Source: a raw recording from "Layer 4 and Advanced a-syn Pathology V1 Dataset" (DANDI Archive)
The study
Alpha-synuclein preformed fibrils, which seed Lewy-like aggregates, were injected into mouse primary visual cortex (V1), and neuronal calcium was imaged there in living mice: layer 4 at 3-6 months after injection, and another mouse line at an advanced stage of pathology.

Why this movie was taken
It is a visual stimulation run (labelled DG, read as drifting gratings) in Scnn1a-Cre:GCaMP8s mouse 1271, 6 months after injection. The file does not say whether this mouse got fibrils or was a control. GCaMP8s, mainly in layer 4 excitatory neurons, brightens when they fire; it does not label aggregates. Left: two-photon fluorescence, fixed contrast. Right: same field, rise above each pixel's 30th percentile in this clip, black 0% to white +61%; fine speckle is noise, embossed edges are tissue motion. The clip covers 0 to 59.6 s: raw frames 187-786 of 1500 at 10 Hz, 4 averaged per frame (0.4 s each), so faster changes are blurred. Frames were rigidly aligned, smoothed and reduced in size; bleaching was not corrected. Stimulus times and scale are not recorded; the picture may be rotated or mirrored.

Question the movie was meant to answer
Which neurons in this field change their calcium signal during the visual stimulation run, when, and how strongly?

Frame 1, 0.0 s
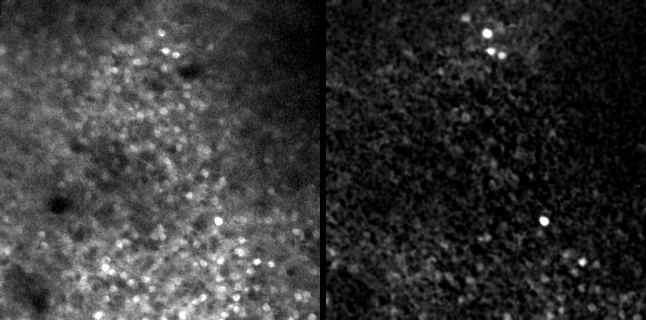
Layer 4 excitatory neurons of primary visual cortex, small and densely packed, are the main cortical target of visual thalamic axons. Those inputs, together with recurrent excitation and local inhibition, set which cells spike to which stimulus. Each action potential opens voltage-gated calcium channels, and GCaMP8s binds the incoming calcium and brightens, then dims over a fraction of a second or longer as the cell clears it. In mouse V1, neurons preferring different orientations are largely intermixed, so a grating should recruit scattered cells rather than one patch. This run asks which cells respond; the wider study asks whether alpha-synuclein pathology alters such responses, though this animal's treatment is unknown.

At this moment activity is sparse. Three neighbouring somata beside a dark, probably vascular gap, plus one isolated cell farther away, stand well above their own low baselines, so they have probably just fired bursts. A cell in the densely labelled region is raised almost as much, by roughly 50%, with weaker neighbours. Most other labelled somata glow in raw fluorescence but show little rise: their brightness reflects indicator level and resting calcium, not firing. The clip begins partway through the recording, so a stimulus may already be on, and whether these cells are visually driven cannot yet be told.

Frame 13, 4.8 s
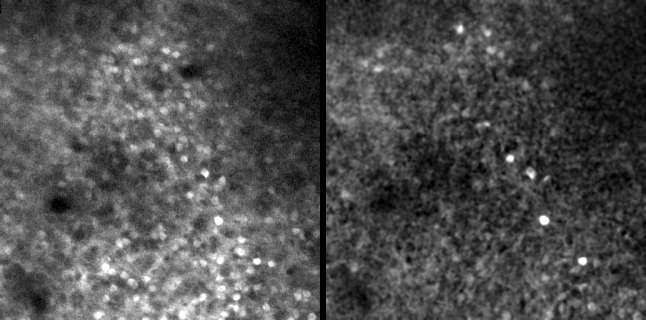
The active set of layer 4 neurons is changing over. The three neighbours beside the vascular gap fade, but not together: one declines from about 1.5 s, while another dips, brightens again around 1.6-2.8 s and has fallen by 4.0 s. This suggests separate spike trains, with calcium clearance taking over as firing slows. A soma on the far side of the field is raised from about 1.6 to 3.2 s, a brief bout of its own. By 4.8 s two nearby somata in the middle of the field and one near the original trio have brightened, after being quiet at 4.0 s, so they probably just fired bursts. A shift in the stimulus could recruit such a new subset, but so could spontaneous activity.

The isolated cell stays strongly raised throughout, near the display ceiling. GCaMP8s should decay well within 5 s, so it is probably still spiking, although slow calcium clearance is possible. The dense-region cell climbs close to that ceiling too, with dips near 0.8 and 3.2 s, suggesting repeated firing. The diffuse haze at 4.8 s could be neuropil activity, but it fluctuates across the field and may partly reflect motion.

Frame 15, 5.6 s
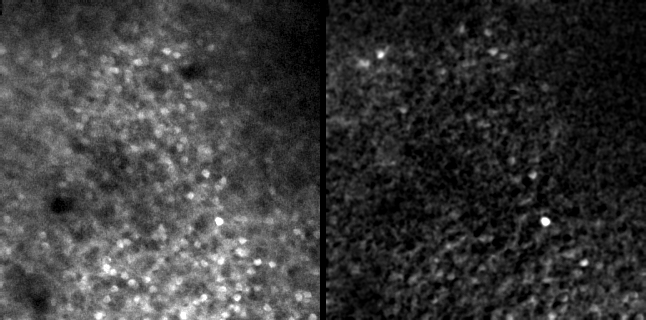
Layer 4 activity changes hands again: the cells recruited at 4.8 s are already fading while a different pair becomes active. Of the two mid-field somata, one is almost back to baseline by 5.6 s and its neighbour remains weakly raised; the soma near the original trio has also largely faded. Falls this quick fit brief bursts ending, with calcium being pumped out and bound as GCaMP8s releases it.

On the far side of the field, two adjacent somata were only weakly above the haze at 4.8 s. One, the cell that was active around 2-3 s, climbs by 5.6 s to its strongest rise so far, so it is probably firing a second bout, with a short process beside it that may be its dendrite; the other holds a modest rise. The isolated cell stays strongly raised, while the dense-region cell dims.

The diffuse haze drops over the same 0.8 s, consistent with a transient wave of neuropil activity subsiding, but the embossed texture in the densely labelled region shows tissue movement, so a focus shift could contribute.

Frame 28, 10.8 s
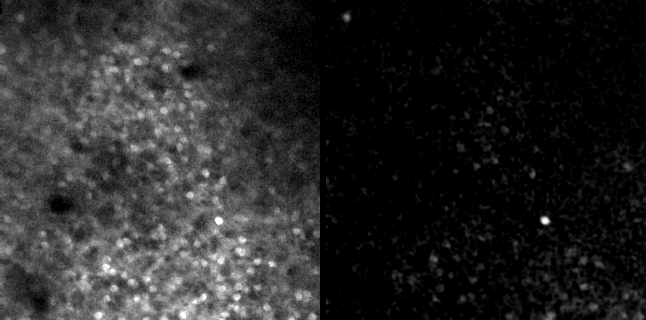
Layer 4 firing thins to very few cells over these five seconds, as the group active at 5.6 s falls quiet. The stronger cell of the far-side pair peaks near 6.0 s, is still clearly raised at 6.4 s, weaker at 7.2 s and nearly at baseline by 8.0 s, as expected when firing stops and calcium is cleared; its partner fades sooner. The dense-region cell brightens again at 6.4-6.8 s with a neighbour, then both subside. One soma near the field's edge becomes newly active, faint at 8.0 s, stronger at 9.2 s and still raised at 10.8 s.

The isolated cell has stayed strongly raised for nearly 11 s, making slow clearance after a single burst unlikely. Sustained firing is more probable, though abnormally high resting calcium is possible, and display saturation could hide modulation.

The haze rises at 6.4-7.2 s, collapses at 8.0 s, returns, then collapses again by 10.8 s. This weakens the earlier reading of one subsiding neuropil wave: repeated neuropil activity or focus shifts could explain it.

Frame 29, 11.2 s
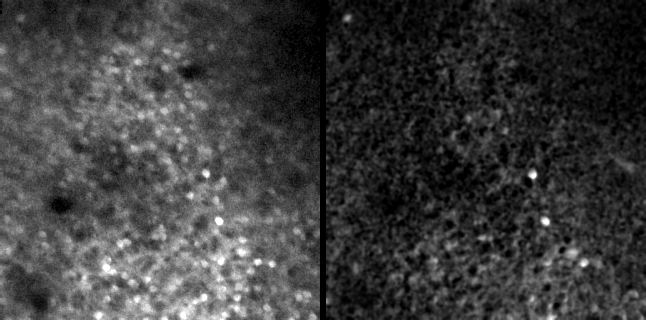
A layer 4 neuron near the isolated cell fires again, jumping from barely above baseline to about +50% within 0.4 s, probably as a burst opens its calcium channels and GCaMP8s binds the incoming calcium. It is one of the two mid-field somata that fired at 4.8 s, so the same cell re-engages after a pause of several seconds. In the densely labelled region, the cell active from the start of the clip also rises again, from near baseline, and a patch beside it moderately. The isolated cell and the one near the field's edge stay raised, so the active set grows by drawing back cells used before.

The haze also returns across the field, but many soma-sized spots, including one touching the newly bright cell, go dark as the surrounding tissue brightens. Neuropil activity alone would not push somata below baseline, so this favours tissue movement or a focus shift as at least part of the haze. Movement could also exaggerate the new rises, though the strongest stands out in raw fluorescence too. An arousal or running bout could cause both movement and neuropil activity, but that is a guess.

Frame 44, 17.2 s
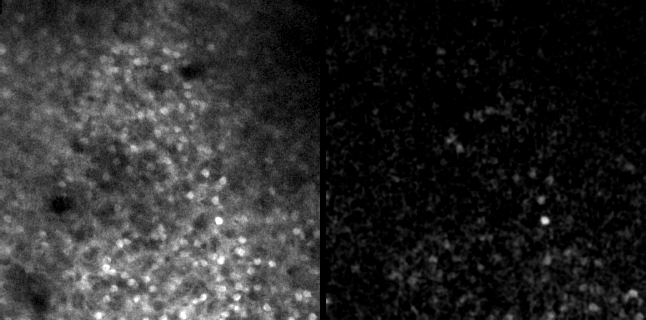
Firing passes among neighbouring layer 4 neurons, then most of the active set falls quiet. The cell that jumped at 11.2 s fades to moderate by 12.0 s and faint by 13.2 s, consistent with a brief burst followed by calcium clearance. A soma between it and the isolated cell then rises modestly at 13.2 s, dips at 14.0-14.4 s, climbs to a strong peak at 16.0 s and is weak by 17.2 s, probably two separate bouts of spiking. Such close neighbours firing at different times suggests differing inputs or tuning, though no stimulus timing confirms this.

The bright soma in the densely labelled region holds its rise through 14.4 s, then drops sharply by 15.2 s; the edge cell also fades after 14.4 s. A soma near the opposite corner jumps at 13.6 s, from about +23% to +57%, stays high to 16.0 s and remains moderately raised at 17.2 s. Only the isolated cell is still strongly raised at 17.2 s.

The haze falls at 12.0 s, returns, then nearly vanishes by 17.2 s, so movement and neuropil activity remain hard to separate.

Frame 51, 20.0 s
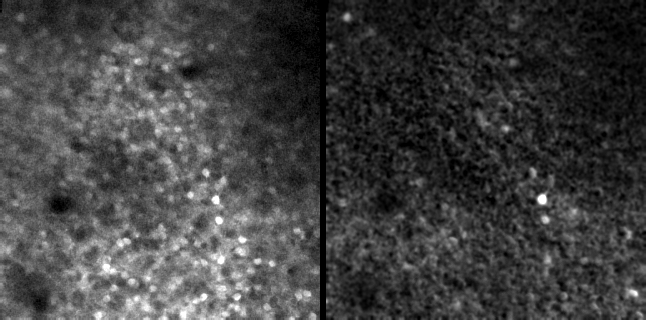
The isolated layer 4 neuron finally eases off while its close neighbour, the soma that peaked at 16.0 s, fires its strongest bout of this stretch. That neighbour is still weak at 18.0 s, clearly raised by 18.4 s, stronger at 19.2-19.6 s, and at the display ceiling by 20.0 s. This staircase suggests spikes adding calcium faster than the cell can clear it, with a final intense burst. The isolated cell is still strong at about 18.0 s, then declines to a moderate rise, so its firing has probably slowed. This weakens the idea of fixed, abnormally high resting calcium, although slow focal drift could also dim a cell gradually. Different tuning or local inhibition could explain the opposite trends, but neither is shown.

A third soma farther along the same side peaks briefly at 19.2 s and then eases. The edge cell that was active from about 8 to 15 s brightens again by 19.6 s and stays raised, so it too re-engages after falling quiet. Haze flickers and returns by 20.0 s, but it cannot explain neighbours moving in opposite directions.

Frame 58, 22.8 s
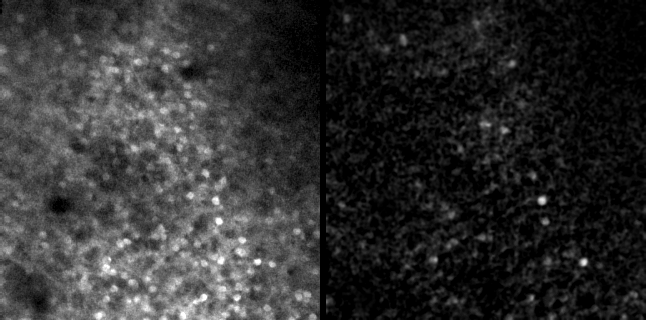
The layer 4 neuron that dominated at 20.0 s stops building calcium and starts to clear it, while firing shifts to another cell. It stays near its peak through 20.8 s, then weakens by 21.6-22.0 s, yet is still clearly raised at 22.8 s. Such a slow fall suggests spiking tapers off rather than stopping, or that a large calcium load takes longer to clear. The isolated cell keeps sliding, to less than half its earlier rise, so its firing seems to be slowing further, or it is drifting from focus.

Two active somata near opposite corners fade by 22.8 s. The dense-region cell that was active in the first seconds and again at 11.2 s, weak at 22.0 s, is raised at 22.4 s and strong at 22.8 s, probably a fresh burst and at least its third bout.

The haze surges at 22.4 s and collapses within 0.4 s, a drop fast enough that motion probably contributes. It spares the dark vascular gaps, so it comes from labelled tissue, although this does not separate neuropil activity from a focus shift. Several modestly raised somata, including one visible during the surge, remain afterward, suggesting some real cellular activity.

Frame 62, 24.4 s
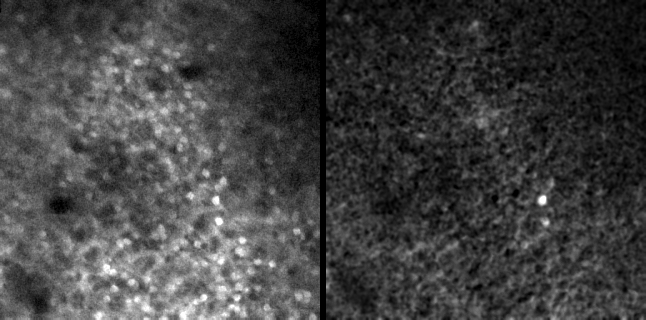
Layer 4 firing shrinks almost to two neighbouring cells, and then one of them apparently fires again. The soma that burst at 22.8 s drops to a weak rise by 23.2 s, is faint by 24.0 s and no longer stands out at 24.4 s. This fits a short spike burst followed by rapid calcium clearance, though movement may have sharpened the first drop. The modestly active mid-field somata also subside by about 24.0 s.

The cell that dominated at 20.0 s settles at a moderate rise from 23.2 to 24.0 s, then jumps to a strong one at 24.4 s. That plateau suggests low-rate spiking, and the jump a renewed burst. The formerly isolated-looking cell beside it stays moderately raised, so the two again behave differently.

The haze returns in the same 0.4 s, and two nearby soma-sized spots fall below baseline. A focus shift is therefore probably inflating the jump, but the haze alone is too weak to account for it.

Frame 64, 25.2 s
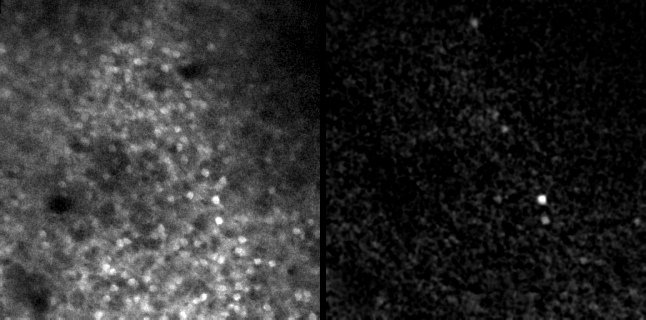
The neuron that jumped at 24.4 s keeps its calcium high, so it is probably still firing. Its rise stays strong through 24.8 and 25.2 s while the haze thins and then nearly disappears. This makes it unlikely that the focus shift proposed earlier produced most of the jump, although the display may be saturated and hide smaller changes in firing. The neighbouring, formerly isolated cell remains only moderately raised, perhaps slightly weaker by 25.2 s, so the two still differ in drive or in calcium handling.

Elsewhere, layer 4 is nearly quiet. A small soma near the far margin stays weakly raised as the haze clears, and another mid-field soma stands out faintly; both could reflect a few spikes, but the rises are small. The two spots that had dipped below baseline recover by 24.8 s, and one is slightly above it at 25.2 s, which fits tissue moving back better than inhibition being released.

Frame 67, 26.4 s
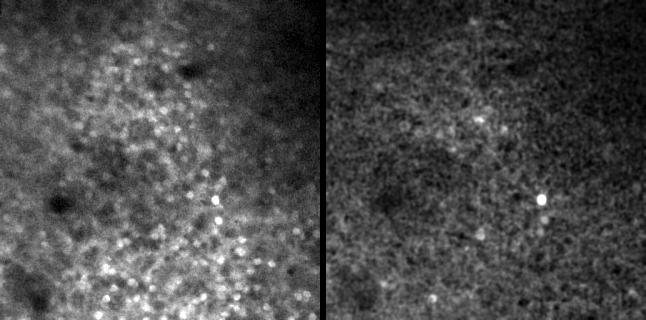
Layer 4 goes from near silence to a sudden, widespread rise in calcium signal. Through 26.0 s the dominant neuron weakens slightly, as if its firing were slowing, then reaches the display ceiling at 26.4 s. Its surroundings rise by about 12 points in the same interval, so much of this step could be haze, although a renewed burst is possible because the clipped display hides its true height. Its close neighbour, the isolated cell, rises by about as much as its surroundings, so it keeps a moderate rise above them and shows no clear change in firing.

Within that same 0.4 s, the haze surges and several quiet somata become raised: one strongly in the upper labelled region with weaker neighbours, one mid-field and one near the margin of the dense lower group. Some weaker rises form rings, as expected when GCaMP8s fills cytoplasm but is largely excluded from the nucleus. This, and the dark vascular gaps, fits synchronous neuropil and somatic activity better than some earlier surges did. A stimulus onset or arousal change could provide shared drive, but neither is shown. A few spots in the dense lower region darken, so a focus shift probably still contributes.

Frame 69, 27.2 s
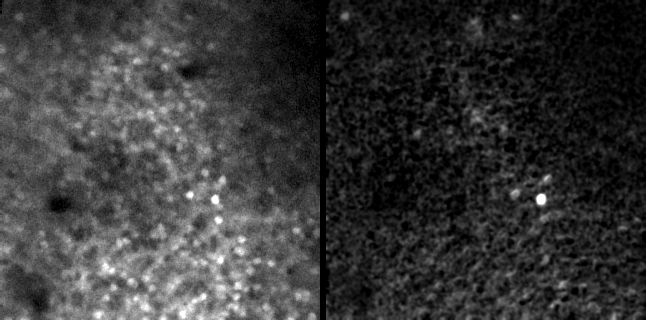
The widespread layer 4 rise proves brief, while the dominant neuron keeps its calcium high and is probably still firing. The haze thins by 26.8 s and is nearly gone by 27.2 s. At 26.8 s, though, the strongly raised soma in the upper labelled region persists and a neighbour brightens further. Because they outlast the haze's first drop and do not change together, those two probably did spike. Both are weak by 27.2 s, and the mid-field soma has also faded.

Two somata flanking the dominant neuron show little rise at 26.8 s, then become moderately raised by 27.2 s, possibly through fresh bursts. One also brightens clearly in raw fluorescence. However, embossed texture appears across the dense lower group and many upper somata blur at the same moment. Tissue movement could therefore be bringing these two into focus while hastening the apparent fading elsewhere, so persistence in later frames would be the better evidence of firing.

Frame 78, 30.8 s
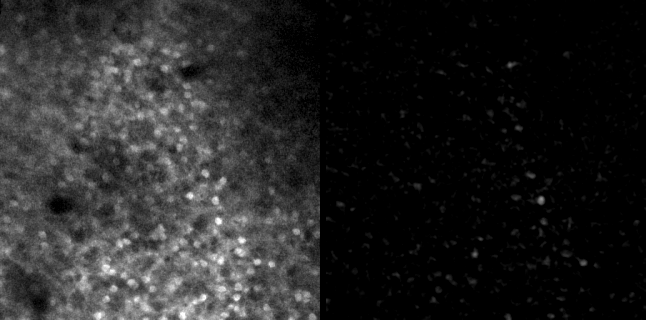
The dominant layer 4 neuron finally winds down, after high calcium since 24.4 s. Its rise is still strong at 28.0 s, eases through 28.4-28.8 s, and is only moderate from 29.6 to 30.8 s. A decline spread over seconds fits spiking that tapers to a lower rate better than an abrupt stop. Its close neighbour, the formerly isolated cell, stays weakly raised.

The two flanking somata from 27.2 s do not persist: both are gone by 28.4 s, one of them already by 27.6 s, so tissue movement or a few spikes explains them better than sustained firing.

In the dense lower group, single cells take brief turns. The one active in the first seconds, at 11.2 s and at 22.8 s rises at 27.6 s and peaks at 28.0 s, yet another short burst, and fades within about a second; another peaks modestly at 28.8 s; a third is raised at 30.0-30.4 s and weak by 30.8 s. The same cell returning several times shows that some neurons re-engage. The haze and embossing at 30.4 s make that last rise less certain. The near-total loss of haze by 30.8 s is again fast enough to suggest a focus shift as well as quieter neuropil.

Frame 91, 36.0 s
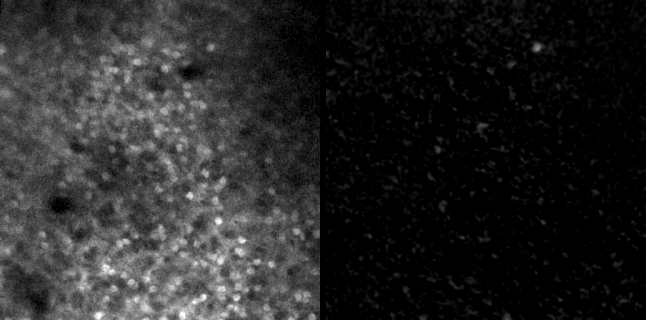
The dominant layer 4 neuron and its formerly isolated neighbour lose nearly all of their rise, leaving the field almost silent before two other cells fire. The dominant neuron is weak at 31.6-32.4 s, faint at 33.6 s and barely distinguishable at 34.4 s, as expected when spiking dwindles and calcium extrusion catches up. Its neighbour's loss of rise argues against fixed, abnormally high resting calcium, but not strongly: that cell is still among the brightest in raw fluorescence and has dimmed gradually, and the soma pattern is slowly changing across the field, so focal drift may share the decline.

By 35.2 s, two widely separated somata jump from near baseline to strong rises, one past the upper vascular gap and one mid-field. Both also brighten in raw fluorescence, so each probably fired a burst. At 36.0 s the mid-field cell is only weak while the other remains moderate, suggesting a shorter burst in the first or continued spikes in the second. Shared visual drive is possible, but one coincidence cannot establish it.

The haze flickers up at 32.4 and 33.2-33.6 s, collapses at 34.4 s, and returns at 35.2 s, but is far too weak to explain these two compact rises.

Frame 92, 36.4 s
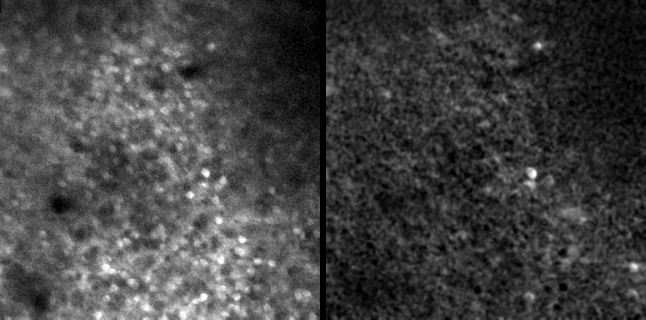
One layer 4 neuron on the flank of the labelled region fires a probable burst, going from near baseline to the strongest rise in the field, about +50%, within 0.4 s. It is the same soma that fired at 4.8 and 11.2 s, so it re-engages after some 23 s with little activity. Its whole soma brightens in raw fluorescence too, as expected if calcium entering with spikes binds GCaMP8s throughout the cytoplasm. A small structure touching it rises moderately and a neighbour on its other side weakly. They could be separate cells sharing input or, for the touching one, a process of the same neuron. A compact cell near the margin also rises, while the one past the upper vascular gap remains raised, so its firing probably continues. The mid-field cell sinks into its surroundings.

The haze returns at the same moment, and several soma-sized spots in the dense lower group fall below baseline, again suggesting a focus shift. That makes the weaker rises uncertain, including a broad diffuse patch that could be out-of-focus neuropil or a cell just outside the plane, but it is unlikely to account for the strongest soma.

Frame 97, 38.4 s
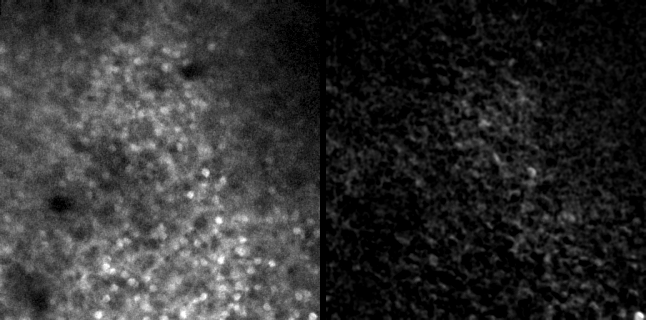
The layer 4 neuron that burst at 36.4 s stops adding calcium and clears it, while a different cell begins to fire. Its rise is already smaller at 36.8 s, moderate at 37.2 s and little above its surroundings at 37.6 s, the pace expected as GCaMP8s releases calcium after a short burst. It is weakly raised again at 38.0-38.4 s. Because embossed texture crosses the tissue at 37.6 s, movement probably hid residual calcium there, although a few new spikes could also explain the return.

The compact margin cell is only weak by 37.2 s, and the one past the upper vascular gap fades gradually too, to faint by 37.6-38.0 s, so spiking probably tapered in both. The structure touching the burst cell loses most of its rise by 36.8 s, leaving its identity unresolved.

At 38.0 s a soma at the field's extreme corner becomes strongly raised and stays so at 38.4 s, brightening in raw fluorescence too. It probably fired, and the signal survives the haze's collapse at 38.4 s, but movement could have carried this edge cell into view.

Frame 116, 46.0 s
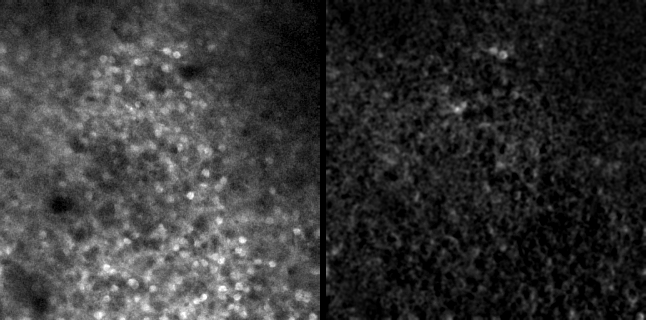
Layer 4 firing keeps passing between scattered neurons, peaking in one compact cell. The corner cell loses its strong rise by 39.6 s. A mid-field soma beside a diffuse streak, perhaps neuropil or a process, and one in the dense lower group are raised at 39.2-39.6 s. By 40.8 s these give way to others, including one bordering a vascular gap, which is itself gone by 42.4 s, fitting short bursts.

A small body in the upper labelled region climbs at 41.2 s, reaches the display ceiling at 41.6 s and is still by far the strongest at 42.4 s, brightening in raw fluorescence too, so it probably fired intensely for about a second. It falls from 43.2 s and is weak by 44.8 s as calcium clears. A touching spot then appears and strengthens by 45.6-46.0 s, either a neighbour or part of the same neuron. Two somata near the upper vascular gap are also moderately raised at 46.0 s. They are two of the trio active at the start of the clip, and one of them was also raised at 40.4 s, so these cells re-engage after more than 30 s.

At 43.6 s almost the whole field falls below baseline, even sparsely labelled tissue, while somata stay sharp. A general brightness change explains this better than neuropil silence and may have contributed to earlier haze collapses.

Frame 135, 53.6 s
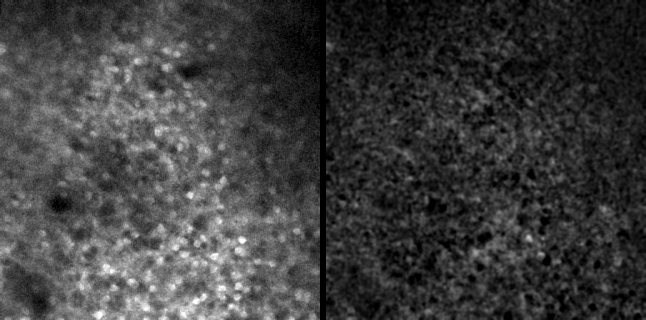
Layer 4 firing dwindles to a few isolated bouts. The spot that was strengthening in the upper labelled region at 46.0 s is weaker at 47.2 s, strong again at 48.4 s and lost by 49.6 s, which suggests two bouts of spiking. A mid-field soma and a more diffuse body on the sparsely labelled side are also raised at 48.4 s; the latter lingers at 49.6 s, so its firing or calcium clearance lasted longer. The pair near the upper vascular gap fades by then.

At 51.2 s almost every cell and the surrounding tissue are below baseline while somata stay sharp, again favouring a general brightness drop. Straight afterwards one soma in the dense lower group fires the clearest burst of this stretch: raised at 51.6 s, near +60% at 52.0 s while still in focus, and weak by 52.8 s.

The haze surges by 52.4 s, yet many soma-sized spots darken and somata blur, so a focus shift is more likely than recruitment of the whole network. Two other lower-group somata stand out at 52.8 s, and one is still moderately raised at 53.6 s. They may have fired a few spikes, but they appear just as the focus moves, so they could be cells carried into view.

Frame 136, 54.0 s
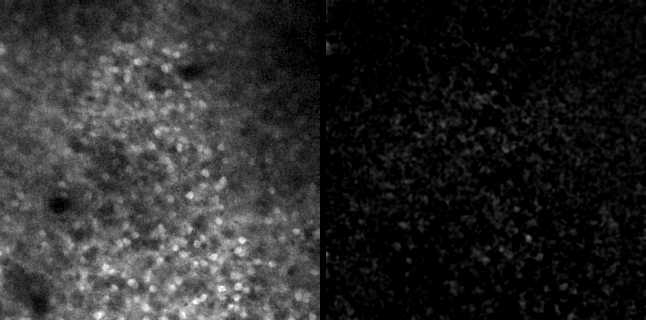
Layer 4 falls back to near silence, and one soma in the dense lower group is the only cell that still stands out. It was moderately raised at 53.6 s and remains visible at 54.0 s, in the same place but at less than half the rise, while its surroundings fall to baseline. Because it outlasts the haze, it may have fired a few spikes and now be clearing calcium, but it appeared during a focus shift, so a cell carried briefly into view cannot be excluded. A few other lower-group somata are faintly raised, too weakly to separate from residual movement.

The haze collapses across the whole field within 0.4 s, while many of the sharply dark, soma-sized spots lose their contrast. That fits tissue returning to its usual focal plane better than a network-wide burst ending. A general brightness drop or quieter neuropil could add to the fall, and could hide weak firing.

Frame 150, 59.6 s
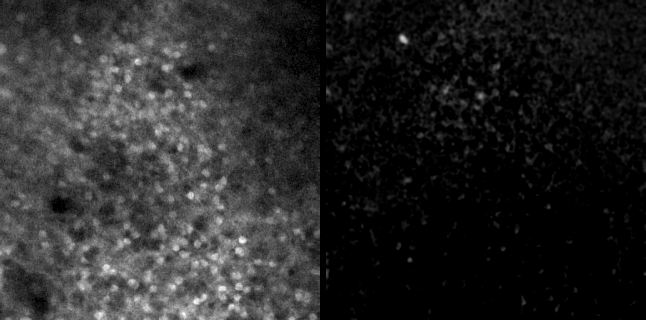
One layer 4 neuron outside the densely labelled upper region fires the last clear bout of the clip while most of the population stays quiet. It is near baseline at 56.4 s, moderately raised at 56.8 s and at the display ceiling by 57.2 s, where it stays to about 58.0 s, as if repeated spikes added calcium faster than the cell could clear it. Its rise outlasts the haze that surges and collapses around it and is still clear at 59.6 s, at about +39%, so firing probably tapers rather than ends abruptly. Its soma brightens in raw fluorescence too, and the same cell was briefly and weakly raised at 22.4-22.8 s. Two smaller neighbours in the upper region brighten with it at 57.2 s but are gone within a second; shared drive is possible, although they coincide with the haze.

A soma in the upper labelled region is weakly raised at 56.0, 56.8 and 59.6 s, perhaps from a few spikes. The lower-group cell from 54.0 s has subsided.

At 56.8 and 59.6 s the lower half falls below baseline while even sparsely labelled tissue in the upper half is faintly raised, so uneven brightness or tilt is likelier than regional silencing.

Across the clip, activity was mostly sparse, scattered and asynchronous; without stimulus times, visual tuning cannot be assigned.

